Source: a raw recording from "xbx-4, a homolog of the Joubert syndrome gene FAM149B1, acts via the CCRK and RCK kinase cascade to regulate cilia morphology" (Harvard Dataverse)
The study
The authors examine XBX-4, the worm homolog of the Joubert syndrome protein FAM149B1, in sensory cilia. The deposit holds time-lapse movies of GFP-tagged XBX-4 in amphid, phasmid and AWA cilia of wild-type and dyf-18 mutant worms, with kymographs and particle velocity measurements. DYF-18 is the worm CCRK kinase.

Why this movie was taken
It is one of many recordings made to look for XBX-4 particle movement in cilia and compare genotypes. All were deposited, including ones filed as not moving or discarded, so movement should not be assumed. This one shows the head of a live dyf-18(ok200) mutant at the cilia of the AWA olfactory neuron. Grey is XBX-4::GFP (488 nm), from a gpa-4-derived AWA promoter (promoter and tag order inferred from the file name); dendrites and autofluorescence may also appear. Single plane, 205 frames, 0.302 s apart, 0 to 61.6 s, 0.133 µm per pixel, 512 x 512 px. Each frame averages 3 raw frames taken 100.7 ms apart, which can blur fast motion. Smoothed, fixed contrast, gamma 0.5, no bleach correction; bright spots may clip. Probably motion-aligned, so shifting black borders and whole-image jumps can be artefacts. No stimulus recorded; age, immobilisation and orientation unknown.

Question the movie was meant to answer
Where is XBX-4::GFP in AWA of a dyf-18 mutant, and do any particles move along the cilia and, if so, how fast?

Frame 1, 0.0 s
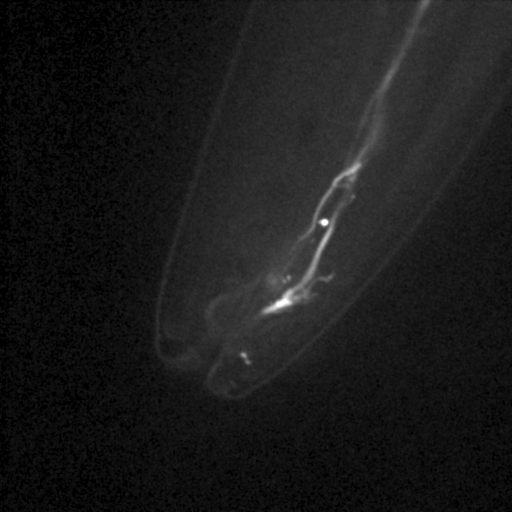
AWA is a paired olfactory neuron that senses volatile attractants such as diacetyl. Its dendrite runs forward to the nose, and in wild-type worms it ends in finely branched cilia enclosed by sheath glia. Other work shows that intraflagellar transport (IFT) motors build and supply these cilia, and that the kinases DYF-18 (CCRK) and DYF-5 restrain AWA cilium elongation and promote branching (PMC9391949). The movie asks where XBX-4 sits without DYF-18, and whether any of it travels along the cilia.

At this moment XBX-4::GFP is abundant in the dendrite and not confined to a few ciliary points. Two labelled processes lie between a bright fork and the nose. One thins and fades noseward, probably leaving the focal plane; the stouter one meets a strongly enriched, tapered zone with short, crooked side branches. That zone could be a ciliary base or a misshapen cilium. Either process could be dendrite, or a cilium that has turned back from the nose: wild-type recordings from this study show a stalk opening into a forward tree, whereas other dyf-18 worms show a hooked cilium with a rearward limb. Without a base marker I can't decide, nor tell whether both processes belong to one AWA.

The intense dot between the processes and the specks near the lips may be protein clumps or autofluorescent granules. A single frame cannot show transport.

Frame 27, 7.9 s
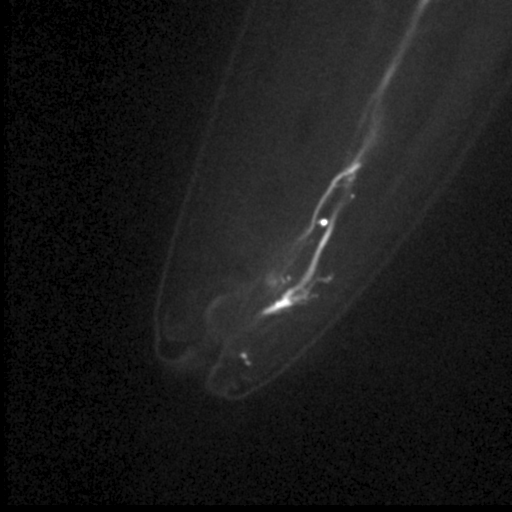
AWA is already moving XBX-4::GFP, although its main pools stay in place. A compact bright particle creeps along the stouter process away from the nose, leaving the region just behind the tapered zone and covering about 4 µm by 8 s, at roughly 0.6 µm/s. Along the thinner process a much fainter, faster particle also runs rearward near 3 s, at about 1.7 µm/s. In the knobbed twig farther back, faint pulses run outward to the knob at a little over 1 µm/s, and the knob flickers as they come.

Such directed runs look like motor-driven transport rather than diffusion. In other C. elegans cilia, anterograde IFT runs at about 0.75 µm/s in middle segments and 1.2 to 1.3 µm/s distally, and retrograde IFT at 1.1 to 1.35 µm/s (PMC3112216), so these speeds lie in or somewhat above that range. Whether 'rearward' means toward a ciliary tip or back to a base depends on where the cilium begins, which this strain does not mark.

The tapered zone and its crooked branches keep their shape, and no particle can be followed inside so bright a pool. The intense dot keeps its position relative to the neighbouring processes, so it is not travelling cargo.

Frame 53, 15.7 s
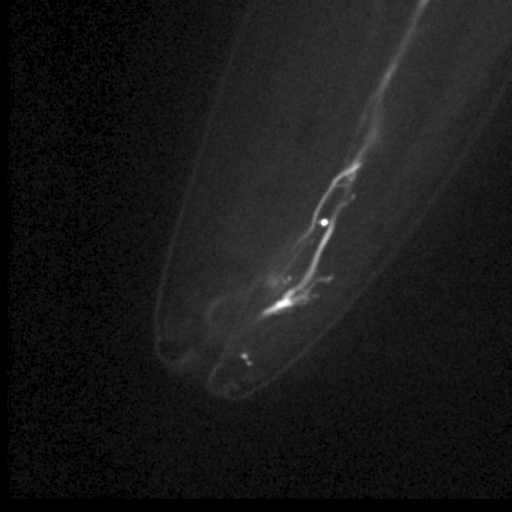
AWA keeps sending XBX-4::GFP rearward. The slow particle in the stouter process nearly halts just short of the intense dot from about 10 to 13 s, then sets off again at about 0.5 µm/s, as motor cargo does when it pauses and re-engages its track. In the thinner process at least two faint particles pass away from the nose, near 10 and 15 s, each at 1.7 to 1.8 µm/s. None clearly runs the other way, though faint ones could be missed.

The pools themselves do not redistribute: the tapered zone stays enriched and its crooked branches keep their form. The knob on the twig beside the stouter process dims near 11 s and partly recovers by about 14 s, and now reads as the end of a short, curved twig joined to that process. Cargo arriving, a small focus shift, or both could cause this, since the head outline also changes slightly.

XBX-4-filled branching therefore isn't confined to the tapered zone. The process may itself be ciliary, or the twig may be an ectopic dendritic branch; without a base marker, both remain possible.

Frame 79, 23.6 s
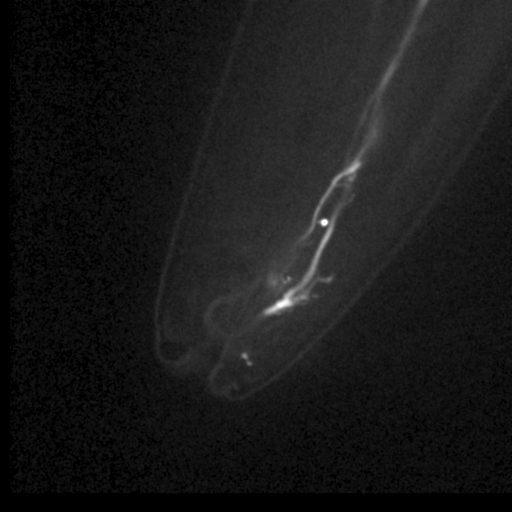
AWA's XBX-4 traffic is at its clearest here. In the thinner process one bright particle runs rearward from about 16 to 22 s at close to 1.6 µm/s, covering some 5 µm of its course between 18 and 21 s, and a fainter one follows about 3 s behind at the same speed. Both are lost in the enriched patch at the fork, so they may unload there or simply become invisible against it. The uniform speed and single direction suggest one kind of motor on uniformly oriented microtubules.

In the stouter process the slow particle passes the intense dot at about 17 s and moves on toward the knobbed twig before it is lost near 18 s. It has then travelled about 7 µm in 16 s, pause included. The dot itself does not move as the particle passes, so it is not cargo on the same track.

The knob brightens near 20 s and dims by the end of the interval, which fits either arriving cargo or focus. The tapered zone and its side branches keep their form, and the two small specks near the faint end of the thinner process stay as they were.

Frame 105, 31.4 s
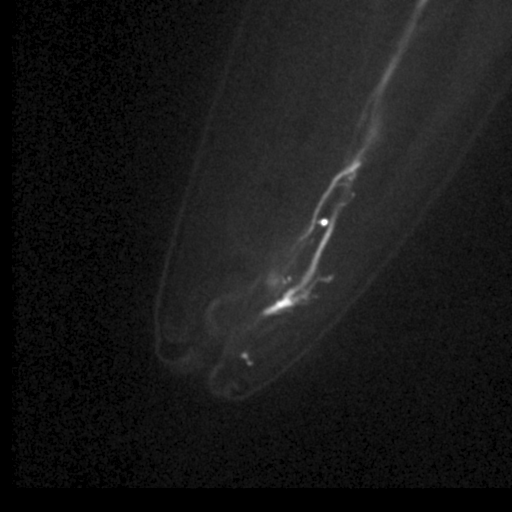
AWA's rearward XBX-4 traffic continues more sparsely. One faint particle passes along the thinner process near 25 s at about 1.5 µm/s, and none can be followed in the stouter process now that the slow one has gone. Traffic in this neuron therefore comes in bursts rather than at a fixed rate.

The curved, knobbed twig behind the tapered zone sharpens again in the same place, and its knob brightens to a peak near 30 s while faint pulses run along the twig toward it at about 1.5 µm/s. So the twig is a lasting branch, and part of the knob's flicker is probably XBX-4 arriving, as at the tip of a supplied process; focus may add to it. The tapered zone, its side branches, the intense dot and the specks near the lips stay put.

Other work on AWA indicates that DYF-18 acts through DYF-5 to limit ciliary elongation and promote branching (PMC9391949). Overgrown or misdirected cilia could therefore explain these processes, but this movie shows no microtubules and can't test that.

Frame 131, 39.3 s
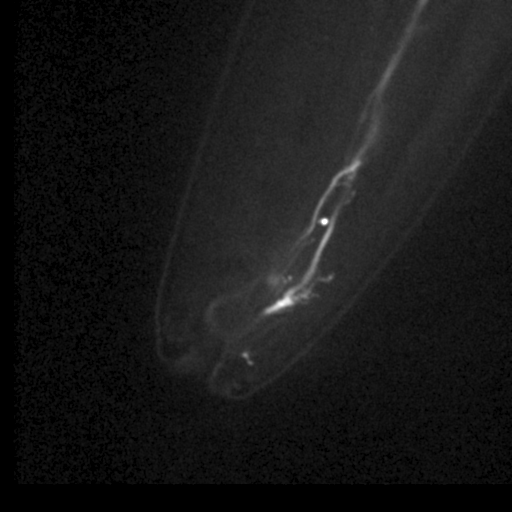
AWA's traffic picks up again. At least three faint XBX-4::GFP particles run rearward along the thinner process, near 35, 37.5 and 39 s, at 1.6 to 1.9 µm/s, and none is clearly seen returning. Movement that repeats in one direction for this long should carry XBX-4 steadily toward the fork, yet the enriched patch there does not visibly fill, so material may leave it as fast as it arrives or the particles may carry little.

The knob of the twig brightens once more near 35 s, with pulses again running toward it at about 1 µm/s, and then softens. The tapered zone, its longest side branch and the intense dot hold their places.

Behind the fork, the labelled tract consists of a main strand and a fainter one beside it, so more than one labelled process may run there. That could be one splitting dendrite, two overlapping ones, or a dendrite with a rearward cilium alongside. The paired specks near the lips keep their spacing, and I see no link between them and the neuron.

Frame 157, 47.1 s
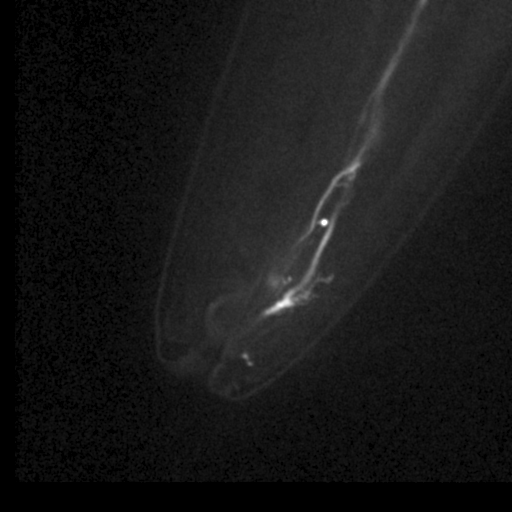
AWA's XBX-4 pools hold their places through 47 s while sparse rearward traffic continues in the thinner process; the clearest particle passes close to 47 s at about 1.65 µm/s. No particle can be followed in the stouter process or the tapered zone.

The knobbed twig farther back changes most. Its knob sinks almost to the level of the surrounding tissue by about 45 s, and no pulse can be followed along the twig any more. The knob loses far more of its signal than the rest of the neuron does, so bleaching alone cannot explain it. The twig has probably tilted or drifted out of focus, since the head outline shifts a little too; a fall in delivery to its tip is the other possibility, and the movie can't separate them.

The enriched zone no longer clips, and it is about a fifth dimmer than at the start. The stouter process and the lip specks have dimmed to a similar degree, as expected from bleaching, so this is not evidence that XBX-4 drains from the zone. Balanced exchange remains possible.

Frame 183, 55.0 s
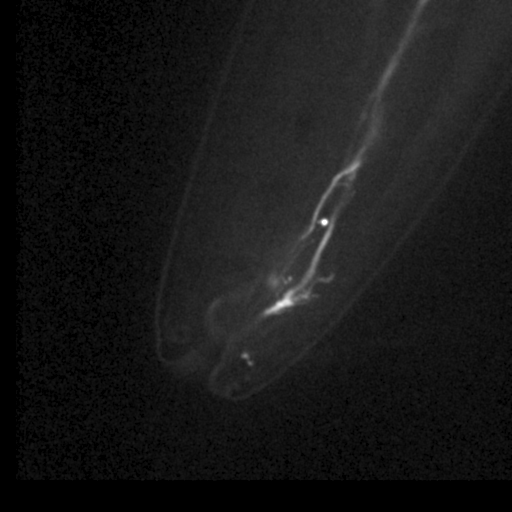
AWA now sends XBX-4::GFP rearward in a second burst. Three or four particles pass along the thinner process between about 49 and 52 s, most at 1.4 to 1.8 µm/s, again all away from the nose. The same speed and direction as in the earlier bursts imply that the track and its motors have not changed; only the number of particles released onto it varies.

The process continues noseward of the point where it fades, as a faint strand heading for the diffuse patch and small specks beside the tapered zone. The particles come from that side, which supports the first note's guess that the process leaves the focal plane there rather than ending. If that strand leads back to the tapered zone near the nose, the thinner process would be a cilium that turned rearward and this traffic would be anterograde. If the base lies at the fork, it would be retrograde. I still see no clear connection.

The tapered zone, its side branches and the intense dot beside the stouter process keep their places.

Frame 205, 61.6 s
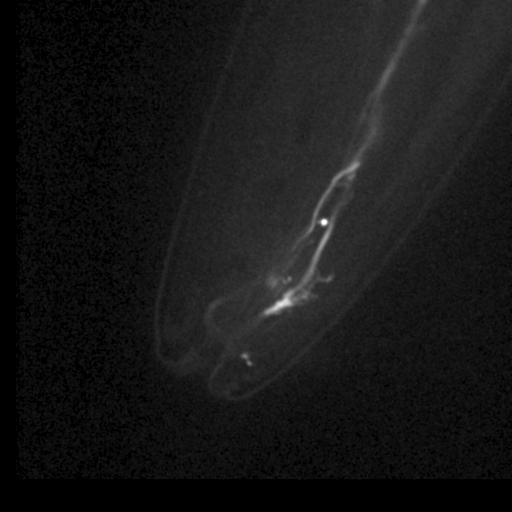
AWA ends the minute still transporting XBX-4::GFP: two more particles run rearward along the thinner process near 56 and 57 s, at about 1.8 to 1.9 µm/s. The larger pools stay where they were, with the tapered zone strongly enriched and its side branches unchanged in form. The intense dot has never left its position beside the stouter process, so for this minute it behaves as a fixed clump or granule.

Both the tapered zone and the stouter process have lost about 30% of their signal since the start, while the thinner process, where traffic passes, has lost about 15%. Fresh XBX-4 arriving could explain the difference, but so could focus, so I would not lean on it.

So without DYF-18, XBX-4 still reaches AWA's nose-side endings and still moves in directed runs; this kinase is not needed for such movement. Whether the runs are anterograde or retrograde needs a marker for the ciliary base, and whether their number or speed is abnormal needs matched measurements in wild-type worms. Bleach-and-recovery would separate anchoring from exchange in the bright zone.

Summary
AWA is an olfactory neuron that carries receptors and ciliary proteins along its dendrite to cilia near the nose. In other work, IFT motors supply these cilia, while DYF-18 and DYF-5 restrain their elongation and promote branching (PMC9391949).

In this dyf-18 mutant, XBX-4::GFP fills the dendrite and two processes between a bright fork and the nose. It is strongest in a tapered zone bearing short, crooked side branches. These pools kept their places from 0 to 61.6 s, but XBX-4 was not still. Faint particles ran rearward along the thinner process in repeated bursts, clearest at 16 to 22 s and 49 to 52 s, at about 1.7 µm/s. One slow, bright particle crept rearward along the stouter process from the start, paused at about 10 to 13 s near the intense dot, and was lost near 18 s, averaging 0.45 µm/s. Pulses also ran toward the knob of a twig behind the zone, in the first 8 s and again between about 24 and 39 s. That knob flickered, then faded for good by about 45 s, probably mainly through focus.

XBX-4 therefore reaches AWA's endings and moves directionally without DYF-18. The tapered zone, stouter process and lip specks all dimmed by about 30%, as bleaching would cause, so there is no sign that the pool drains.

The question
The movie answers both parts, with one gap. XBX-4::GFP occupies the dendrite, both processes and, most strongly, the tapered zone throughout.

Particles do move. Along the thinner process about 11 to 16 could be detected in the minute, all away from the nose, with a median near 1.7 µm/s (middle half 1.6 to 1.8). No convincing noseward particle was found there, though faint ones could be missed. The stouter process carried one clear slow particle, and none could be followed inside the tapered zone.

The gap is what 'rearward' means. In other C. elegans cilia anterograde IFT runs at about 0.75 to 1.3 µm/s and retrograde at 1.1 to 1.35 µm/s (PMC3112216), so the fast particles slightly exceed both and speed alone doesn't decide. Without a base marker I can't name the direction, and a dyf-18 effect on speed needs matched wild-type tracks.

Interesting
1. The thinner process may be a cilium that has turned back from the nose, with its tip at the enriched fork. Another dyf-18 worm shows a hooked cilium whose rearward limb carries particles away from the hook, toward a bright end, at about 0.9 µm/s; the two wild-type worms compared have forward trees instead. If so, the traffic here is anterograde. If the base is at the fork, it is retrograde. I lean to the first, with moderate confidence. A transition-zone marker would settle it.

2. Short twigs leave the tapered zone, and a knobbed one leaves the stouter process. One wild-type worm also has short, crooked twigs behind its stalk, so they need not be a dyf-18 defect. Ectopic branches from the AWA ciliary base are known in worms lacking IFT, and contain microtubules (PMC11593760). Pulses running to the knob suggest that twig has a motor track. Tubulin and base markers, with dyf-18 rescue, would test this.

3. The intense dot held its place for the whole minute, even as the slow particle passed it. It could be an XBX-4 aggregate, an autofluorescent granule, or material taken up by sheath glia. I'm confident it showed no net travel, but not of its identity. A second spectral channel, a glial marker and photobleaching would separate these.

